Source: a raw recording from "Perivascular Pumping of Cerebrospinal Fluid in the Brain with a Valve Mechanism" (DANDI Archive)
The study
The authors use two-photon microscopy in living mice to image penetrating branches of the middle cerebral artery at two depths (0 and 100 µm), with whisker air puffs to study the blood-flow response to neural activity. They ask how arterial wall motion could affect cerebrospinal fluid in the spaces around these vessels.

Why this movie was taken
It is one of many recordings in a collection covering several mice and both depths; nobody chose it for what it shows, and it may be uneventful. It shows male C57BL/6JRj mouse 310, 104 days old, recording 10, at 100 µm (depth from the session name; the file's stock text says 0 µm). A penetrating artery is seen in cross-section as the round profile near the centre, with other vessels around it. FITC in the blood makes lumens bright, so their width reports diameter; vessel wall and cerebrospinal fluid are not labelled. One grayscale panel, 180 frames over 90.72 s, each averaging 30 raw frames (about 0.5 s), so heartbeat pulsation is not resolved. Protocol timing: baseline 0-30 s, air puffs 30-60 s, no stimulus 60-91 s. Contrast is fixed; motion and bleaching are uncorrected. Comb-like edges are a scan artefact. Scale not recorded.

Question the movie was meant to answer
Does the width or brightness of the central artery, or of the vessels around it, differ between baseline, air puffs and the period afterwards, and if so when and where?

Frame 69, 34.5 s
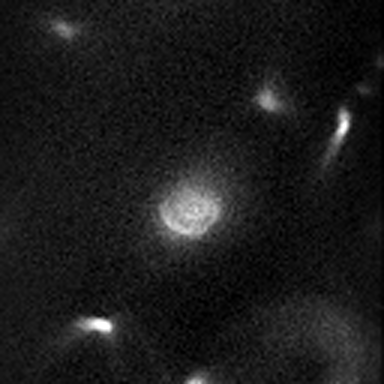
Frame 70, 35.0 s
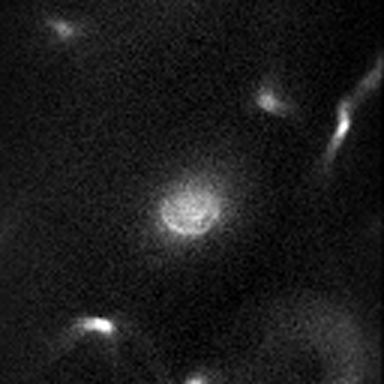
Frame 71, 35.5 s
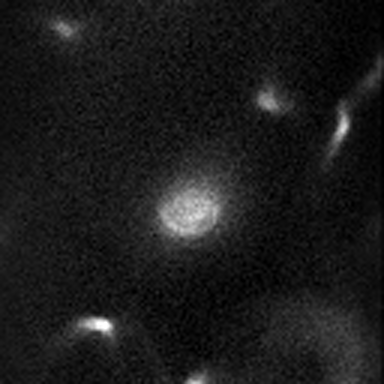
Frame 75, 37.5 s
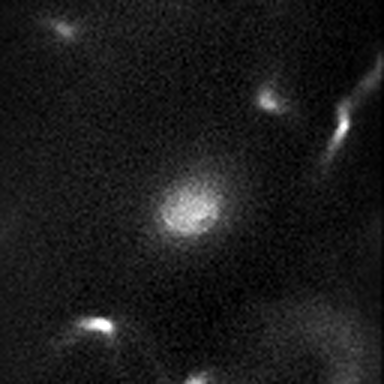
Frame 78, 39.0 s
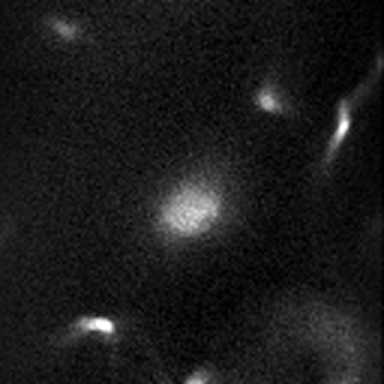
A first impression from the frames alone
Stalled-looking capillary fills at the peak of each arterial dilation. Seen: the dark gaps stay fixed from 0 to 34.5 s and are gone at 35.0 s, as the artery reaches its first peak. A gap is back by 41.6 s, disappears at 47.6-48.1 s at the second peak, and is returning at 48.7 s while the artery is still wide. The main segment does not broaden, and the neighbouring and curved vessels barely change at these steps. Known: fixed unlabelled shadows in dyed plasma are how stalled red cells are recognised. Inference: a brief pressure rise from upstream dilation may free standing cells, and because flow stops while the artery is still wide, the rise rather than the sustained calibre may matter. Other options are a tug or tilt from the moving arterial wall, body movement, or coincidence (two events only). It is not shown that this artery feeds this capillary.

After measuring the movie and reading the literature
Stuck capillary blood cells move as artery widens
In one mouse brain capillary, blood cells that looked stuck began moving at two of the three moments when a nearby artery widened (two recordings), but they also moved at least twice without any widening, so widening was neither necessary nor sufficient and a causal link is untested.

The cause cannot be tested here: no cell velocity, no z-stack, no raw-frame timing, and one repeat, which came out against the idea. Everything concerns one capillary in one mouse.

Dyed plasma is bright and blood cells are dark, so a dark gap that does not move is the usual sign of a stall. For 34.5 s this capillary holds two fixed gaps with a fixed bright pocket between them. At 35.0 s both vanish and the segment flickers. One gap returns at 41.6 s, vanishes at 47.6 s and is fully back by 49.2 s. The signal steps from about 10 to 50 grey levels against noise of 1.

Averaging could not easily create this. Each frame averages 30 raw frames, so moving cells blur into a filled vessel; 'filled' therefore means moving cells or plasma, not proof of sustained forward flow, and back-and-forth motion would look alike. Fixed contrast and threefold enlargement cannot make and unmake a gap. A single optical plane could miss tilt, but the pattern is rearranged and the neighbouring vessel stays within 4%. Other vessels do brighten by 10-15% at the peaks. The outer gap reforms at nearly the same place, also in recording 8, which suggests a preferred lodging point (inference).

The artery peaks at 1.17 and 1.18 times baseline at 35.0 and 48.1 s, and 2 of 2 peaks carry a restart within about a second (circular-shift p = 0.022). But 2 of 4 restarts, at 74.5 and 78.6 s, came after the puffs at resting calibre. Moving frames number 0 of 60 before, 16 of 59 during and 20 of 61 after the puffs. In recording 8 the same capillary stayed plugged through a larger dilation, 1.22 times, and blinked once without one. Pooled, 2 of 3 peaks carry a restart, with p about 0.03, ranging from 0.013 to 0.059 with the settings. These tests were chosen after seeing the data. 'Each arterial dilation' is true only inside this movie.

The best reading is a marginally perfused capillary that stalls and restarts by itself, perhaps more readily when pressure rises briefly. I put help from dilation at about even odds. That the rise matters more than sustained calibre rests on one re-stall with the artery at 1.15 times baseline. Tug and pressure cannot be separated, and whether this artery feeds this capillary is unknown. Mice 311 and 313 showed no comparable release, by eye only.

The source paper could not be opened; the record discusses arteries and cerebrospinal fluid. The nearest paper opened, PMC10495839, already reports fewer stalls around arterial dilation over 65 dilations, with the same pressure explanation. What remains is a clear single-vessel illustration with a failed trial.

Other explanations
1. Coincidence of an intermittently stalling capillary with two dilations: about 0.4. For: 2 of 4 restarts at resting calibre, 20 of 61 post-puff frames moving, failure in recording 8 and its blink at 54.2 s. Against: close timing at both peaks here.
2. Tug or distortion by the expanding artery dislodging cells: about 0.08. For: neighbouring tissue shifted by up to about 1.2 displayed px at the second peak. Against: larger expansion in recording 8 released nothing; later releases had no expansion. Pressure and tug cannot be separated.
3. Focus change bringing the continuation into view: about 0.03. For: no z-stack exists to exclude it outright, and curved and top-left vessels brighten by 10-15% at the peaks. Against: gaps and pocket rearrange, the neighbour is steady, and release recurs at resting calibre.
4. Body movement or startle: about 0.04 as the main cause; behaviour was not recorded. No abrupt whole-field jump at 0.5 s resolution.
Separate and untestable: whether the plug is red cells or a leukocyte (unlabelled, no scale).

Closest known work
Nearest, opened: PMC10495839 (passages), section 'Arterial Dilations Transiently Reduce Stalls', Fig. 5c (caption only read). Stall point prevalence fell by the time of peak arterial dilation and shortly after, n=65 dilations from 9 ROIs, attributed to a transient rise in flow and perfusion pressure. Same: phenomenon, timing, proposed mechanism. Different: population average, described as spontaneous flow changes, 0.57 Hz. Left as new here: only a single-capillary example at about 2 frames/s during whisker puffs, with a failed trial and re-plugging at nearly the same site.
PMC12340613 (opened passages): capillary stalls drop oxygen, which recovers when flow resumes. Same: transient stalls and restarts. Different: no test against dilation in the passages read.
PMC6501506 (Erdener 2019): requested, not open; content not verified.

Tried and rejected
A first artery threshold picked the wrong region in many frames (0.2/1.7 jumps); replaced by a half-mean threshold. A per-frame self-normalised threshold gave smaller, noisier changes (peaks about 1.05-1.07 here), partly because brightening raises its threshold; so the absolute size of dilation depends on method. First test script failed on a library argument. Whole-field shift was biased by the artery, so shifts were measured per structure.
Robustness: with thresholds 18-35, stuck-time rules of 3-6 frames and windows of 1-4 frames, the in-movie p runs 0.011-0.05 and the pooled p 0.013-0.059. One marginal frame (174, 87.7 s) counts as a fifth restart under the loosest rule. Under the strictest, 78.6 s is dropped, leaving three.
Not run: red-cell velocity, raw-frame timing, parent-vessel tracing (no raw data or z-stack). The source paper could not be sought again by title.

